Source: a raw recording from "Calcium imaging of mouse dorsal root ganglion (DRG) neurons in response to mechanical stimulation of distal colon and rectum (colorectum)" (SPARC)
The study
The authors keep the mouse distal colon and rectum (colorectum) attached to its spinal nerves and ganglia in a warm Krebs bath, stimulate the colorectum mechanically and then chemically, and image whole ganglia to learn which neurons respond and where they lie.

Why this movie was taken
It is one of many recordings, not chosen for what it shows and possibly uneventful. It films a live L1 DRG of mouse 20200930 (saline group) by widefield; VGLUT2 sensory neurons express GCaMP6f (brighter when calcium rises). The file name indicates graded distension, steps from 15 to 60 mmHg; onset times are not recorded. Only a small share of a ganglion's neurons serve the colon. Left: fluorescence as deposited, reduced in size. Right: the same field aligned, each spot's rise over its baseline relative to its surroundings (black none, white 6%), lightly smoothed in space and time; it hides field-wide changes, and focus shifts, movement or debris can light it up. Rings or crescents there are probably dust. 175 frames, one in 7 of 1225, so brief events can be missed. No time stamps (complete recordings last about 30 to 35 s); scale not recorded.

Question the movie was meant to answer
Do any neurons in this ganglion change calcium during colorectal distension, and if so which, when and where?

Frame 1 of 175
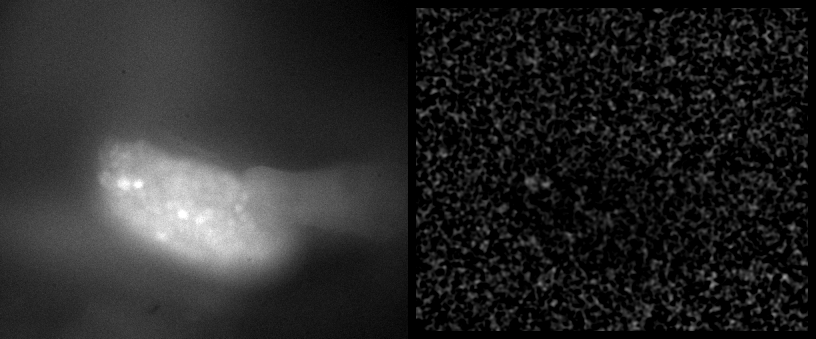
This L1 ganglion holds the cell bodies of sensory neurons whose peripheral axons reach the viscera and body wall, and whose central axons enter the spinal cord. It appears as an oval mass of packed somata that narrows at one end into a paler nerve or root. Colonic afferents at this level are known to run mainly through the lumbar splanchnic nerves. When distension stretches their endings in the gut wall, mechanically gated current triggers spikes that travel along the axon and can invade the soma. Voltage-gated channels there admit calcium, which GCaMP6f reports as a fast rise and slower decay. Graded pressure should therefore recruit a few scattered neurons, with low-threshold cells responding before high-threshold ones.

At the start most of the ganglion looks quiet, and the rise map is mostly noise. A few somata stand out at rest: an adjacent pair near the end away from the nerve and several in the middle. Their brightness alone may mean high resting calcium, strong GCaMP6f expression, poor cell health or a favourable focal depth. The pair also sits faintly above its baseline, possibly from ongoing activity or early bleaching, so I would not call it a distension response.

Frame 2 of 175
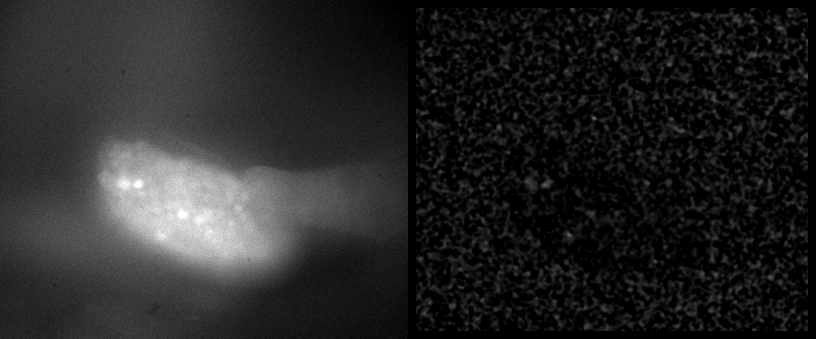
The ganglion stays essentially quiet over this short step, with no sign that a group of afferents has been recruited. The bright pair far from the nerve still sits only slightly above its own baseline, and the excess is already a little smaller. That persistence makes single-frame noise a less likely explanation, but fits slow bleaching or a calcium level clearing from before the recording as well as ongoing firing.

One other soma, already bright at rest near the ganglion's long lower margin, shares this faint excess. It is about the same size as in the pair, roughly one and a half percent, and it too is not climbing. A neuron admitting calcium during a train of spikes should rise over successive frames and then decay more slowly, so a shared, shrinking excess in the brightest cells looks more like bleaching than recruitment. I would keep this cell as a weak candidate only. The remaining changes are noise, much of it outside the ganglion.

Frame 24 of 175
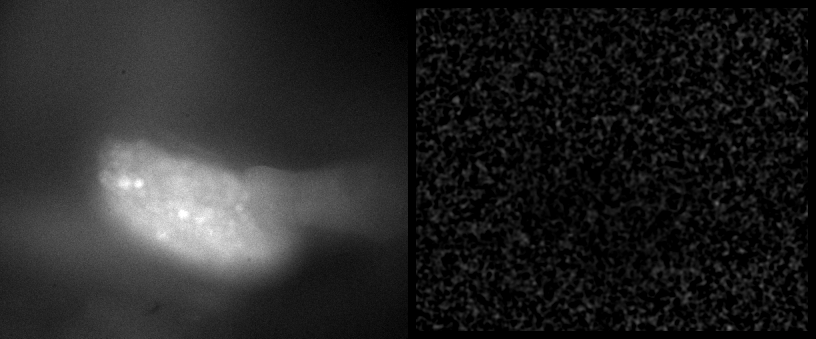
The ganglion's neurons stay at resting calcium through this stretch, roughly four seconds if the recording has the usual length, and no soma shows a rise that builds and then decays. The bright pair far from the nerve and the bright cell near the long lower margin lose part of their small excess over the first several frames, while the whole field dims by nearly two percent. Bleaching is now the simplest explanation for these cells; calcium clearing after earlier activity could still add to it.

The colon has probably begun to be distended. From about frame 8 the ganglion slides by roughly a twentieth of a soma's width, slightly toward the nerve, a shift seen against fixed dust. Two other distension recordings from this animal show a small shift at the same moment, and an L1 ganglion from another mouse during mucosal flow shows none. A gut wall stretched at the far end of the nerve could pull on the ganglion this way.

If this is the lowest pressure, low-threshold stretch afferents should already be firing. None appears among the focused neurons, although deep cells, or cells firing only a few spikes, could go unseen.

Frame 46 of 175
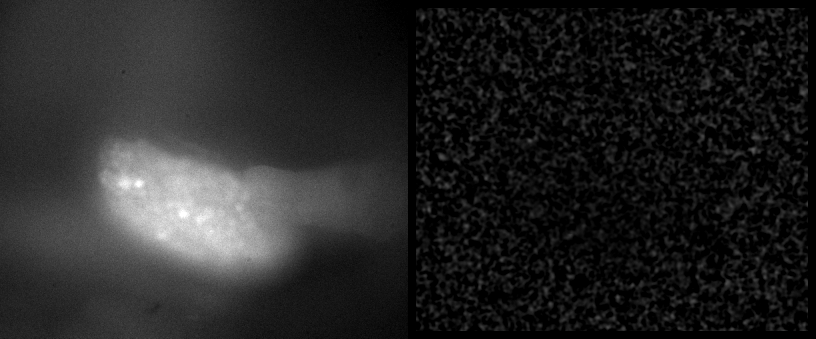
The ganglion's neurons remain at resting calcium through this interval too, with no soma rising above the flicker. The bright pair far from the nerve and the bright cells in the middle show no transients, only a slow fade shared with the tissue around them. That fits strong GCaMP6f expression or a stable, raised resting calcium better than bursts of firing, which should make the signal fluctuate. The brightest middle soma is near the ceiling of the fluorescence picture, so its quiet rests on the rise map.

The ganglion's position probably marks the stimulus. It relaxes a little from about frame 31 and shifts again from about frame 40, and two other distension recordings from this animal move at the same moments. I read this as the first pressure step ending after about 25 frames, four to five seconds, and the second beginning; published work with this kind of preparation used five-second steps (PMC6513768). No visible cell body responds to the release or to the new onset, so low-threshold afferents in good focus are either absent here or firing too little to register. High-threshold afferents would be expected only at later steps.

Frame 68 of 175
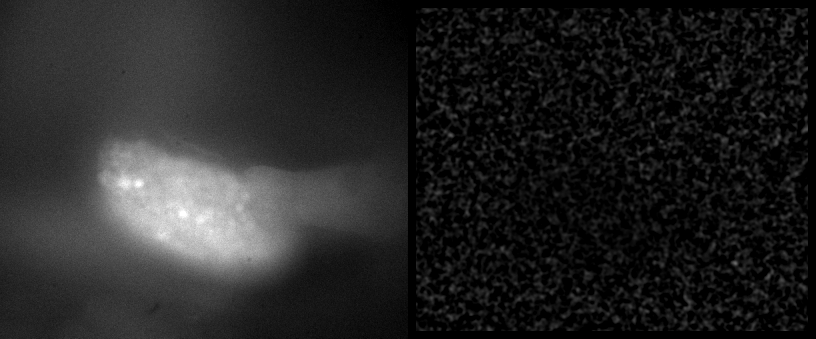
The ganglion's neurons again stay at resting calcium, with no soma building a rise over successive frames, although nearly two fifths of the recording has now passed. The bright pair far from the nerve and the bright cells in the middle show no transients.

The silence is informative, because the colon is probably distended for most of this interval. The ganglion drifts further in the direction of the second shift until about frame 64, then springs part of the way back, as if the pull on its nerve were released; the companion recordings of this animal do the same at the same time. Soma-sized spots across the ganglion change by no more than about half a percent with this step. Responding neurons in an L6 ganglion from another mouse, measured the same way, rise by about one and a half to five percent at their second step. Sustained firing in the well-focused cells is therefore unlikely. Deeper somata, blurred by overlying tissue, could still respond unseen, and a lone spike could be missed.

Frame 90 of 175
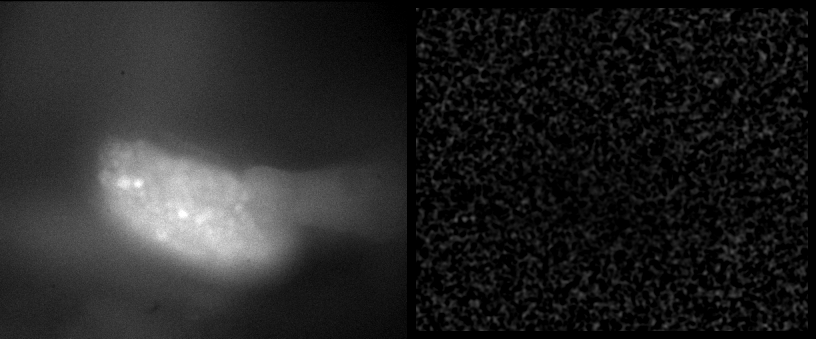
The ganglion's neurons stay at resting calcium as the recording passes its midpoint, and no soma builds a rise that lasts from one moment to the next, even though a third, stronger pull on the tissue has probably begun. From about frame 73 the whole ganglion slides by about a tenth of a soma's width, mostly across its long axis and slightly toward the nerve, and holds there to the end of the interval. This starts about 32 frames after the previous shift, and the other distension recordings from this animal move at the same time. A colon distended to a higher pressure, tugging through the attached nerve, is the likeliest cause; no pressure trace confirms it.

The cells themselves keep their sharpness and brightness. Small frame-to-frame changes in the cell beside the brightest middle soma are no larger than its usual flicker, so they show neither a calcium fall nor a loss of focus. A few faint specks in the rise map lie beyond the ganglion's end, away from the nerve, where there are no visible somata, so I would not count them as responders.

High-threshold afferents could be recruited at such a pressure, but none is visible among the focused neurons so far.

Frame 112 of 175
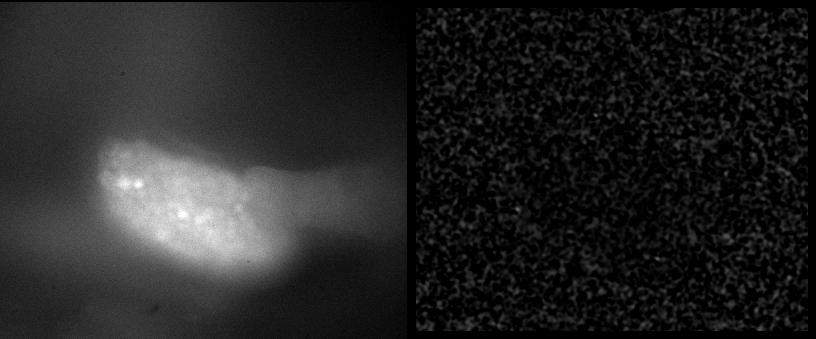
The ganglion's neurons stay at resting calcium, now almost two thirds through the recording, and no soma builds a rise and decays. The third pull ends during this interval: the ganglion moves back over frames 96 to 100, about 25 frames after that shift began, with no cell having followed it. From about frame 105 a fourth and larger shift begins, about a sixth of a soma's width, as would be expected if the colon were now stretched to the highest pressure.

Two pinpoints light up in the rise map with this shift, one at the ganglion's edge below the bright pair, the other near its lower margin toward the nerve. Both are much smaller than a soma and each lies over a dark speck of dust. They appear because the tissue has moved beneath fixed dust, not because calcium entered a cell.

The blurred lower margin also brightens broadly as the ganglion moves, so a rise there needs more caution than one in the sharp middle of the ganglion. The well-focused neurons show no response to the third step, and none yet to the onset of the fourth.

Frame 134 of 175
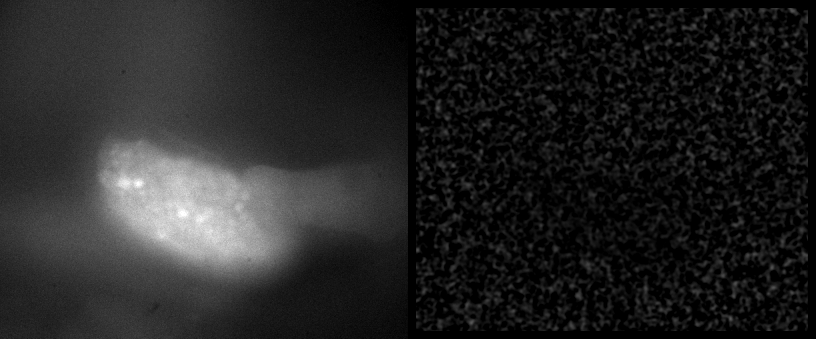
One place in the ganglion may now be responding: a faint, diffuse patch on the blurred lower margin, near the middle of its length, brightens while the fourth and largest pull is held. It could be a deep, out-of-focus afferent admitting calcium. The patch is two to three soma widths across, as such a cell would look, and gains about three percent over the ganglion's interior.

Movement explains part of this, because the whole lower margin brightens by one to two percent while the ganglion is displaced. It does not easily explain the rest. The patch exceeds the margin on either side of it by about one to one and a half percent. When the ganglion springs back at about frames 130 to 132, the neighbouring margin and both dust pinpoints drop within a few frames, but the patch keeps part of its brightness to the end of the interval, as slowly clearing calcium would. A recording of this ganglion at another focal level moves just as far at this time without such a patch, so displacement alone need not produce one.

If it is a neuron, its appearance only at the last step would suit a high-threshold afferent. Confidence is low: no soma can be resolved there. The bright pair, the bright middle cells and the other focused neurons stay at resting level.

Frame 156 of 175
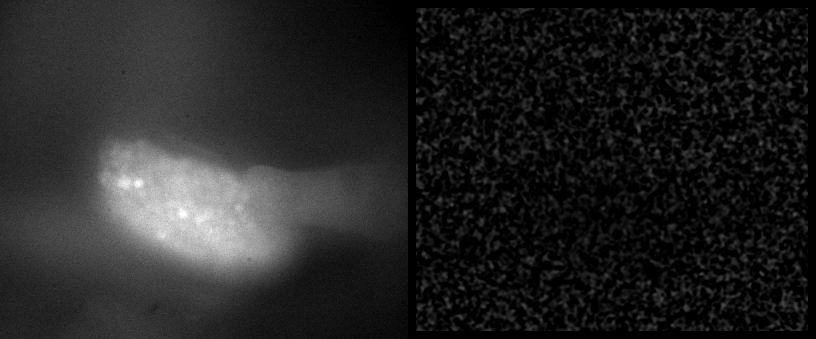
The ganglion's neurons are at or returning to resting calcium, with almost nine tenths of the recording now past, and no soma builds a rise. What is left of the patch at the lower margin fades over the first part of the interval and is near its earlier level by about frame 142, roughly two seconds after the ganglion sprang back. The margin on either side and the two dust pinpoints had already recovered by the start of the interval. That lag fits calcium being cleared from a deep neuron once pressure, and its firing, stopped, but the ganglion also finishes the last small part of its return over the same period, so movement is not fully excluded.

The ganglion then holds almost still, which suggests that the series of pressure steps is over. The cell beside the brightest middle soma, its neighbour and the bright pair show only their usual flicker, with no lasting loss of sharpness. With four probable steps delivered, few or none of the well-focused neurons here are strongly driven colonic afferents.

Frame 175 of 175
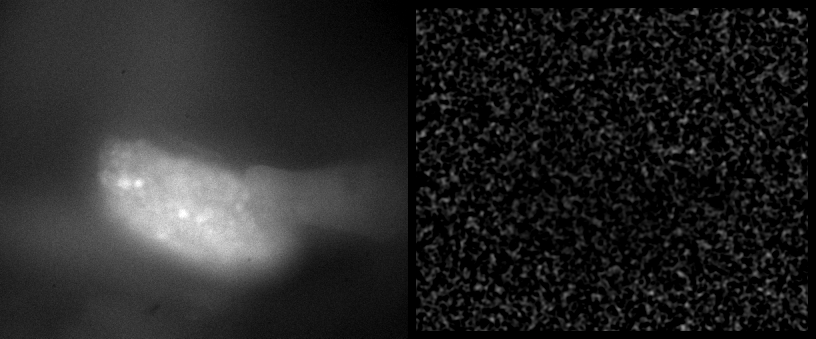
The ganglion's neurons end the recording at resting calcium, with no soma building a rise in this last stretch. The ganglion itself stays still, so the colon is probably no longer being stretched in steps. The bright pair far from the nerve and the bright middle cells show no transients. The slightly stronger flicker at the very end covers empty bath as well as tissue, so it is probably noise from having fewer frames to smooth over, not many neurons admitting calcium together.

For the question asked, I find no convincing distension responder among the well-focused neurons, although the ganglion was probably pulled by four successive distensions. The one low-confidence candidate is the diffuse patch on the lower margin during the fourth. The simplest explanation is that few colonic afferents lie in this focal plane; L1 also serves body wall and other viscera, whose neurons a stretched colon should not drive. Deep cells, weakly firing cells and brief transients could still have been missed. Without a pressure trace or a positive control in this movie, such as a chemical stimulus, the silence cannot show that colonic neurons are absent or unresponsive.

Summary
Sensory neurons in this L1 ganglion carry signals from viscera and body wall to the spinal cord. Stretching the colon should open mechanically gated channels in colonic endings. The resulting spikes can invade the cell body and admit calcium, which brightens GCaMP6f. Graded pressure would be expected to recruit a few scattered cells, low-threshold ones first.

The distensions were probably delivered, because the ganglion is pulled four times, at about frames 8–31, 40–64, 73–97 and 105–130. The onsets are about 32 frames apart, each pull lasts about 25 frames (four to five seconds), and the last is the largest, about a sixth of a soma's width. No well-focused neuron responded to any of them. A diffuse patch on the blurred lower margin brightened during the fourth pull and faded by about frame 142, and may be a deep neuron. The bright pair far from the nerve began slightly above baseline (frames 1–2) and then faded slowly with the field; it and the bright middle somata showed no transients.

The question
I saw no convincing calcium response in any well-focused neuron. Soma-sized spots changed by less than about one percent with each step, against about one to five percent in responding neurons of an L6 ganglion from another mouse at its last three steps. The best candidate is the patch on the lower margin near the middle of its length, from about frame 107 to 142, at the fourth and probably highest step. It rose by about three percent, one to one and a half percent more than the margin beside it, and outlasted the movement by about ten frames. I hold it with low confidence: no soma is resolved, movement brightens the whole margin, and the spot shows changes of about one percent at other times in a companion recording of this ganglion. Timing is inferred from the pull, not from a pressure trace. Deep, weak or brief responses could be missed, so colonic neurons may still be present.

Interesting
1. The ganglion's movement seems to record the stimulus. Another focal level of this ganglion and the T12 ganglion of the same mouse move at the same times, while an L1 ganglion during mucosal flow does not step. The onset spacing fits the five-second pressure steps published for a similar preparation (PMC6513768). I am fairly confident. Synchronised pressure and gut video, with nerve pinning as a comparison, would test it.

2. The patch appears only with the last step. A high-threshold afferent would do this; such fibres are known in the splanchnic pathway, whose cell bodies lie in ganglia from T10 to L1 (PMC6288476). Repeating the highest step while focused deeper at this margin, with a calcium-insensitive reference dye, would separate a neuron from movement.

3. A few somata stay much brighter than their neighbours throughout, and the pair loses its small early excess as the whole field dims. They could express more GCaMP6f, hold raised calcium, be unhealthy or lie in better focus; bleaching is probably enough to explain the early fall. I am confident of the brightness, not its cause. Longer baselines at different light levels and a viability dye would help.

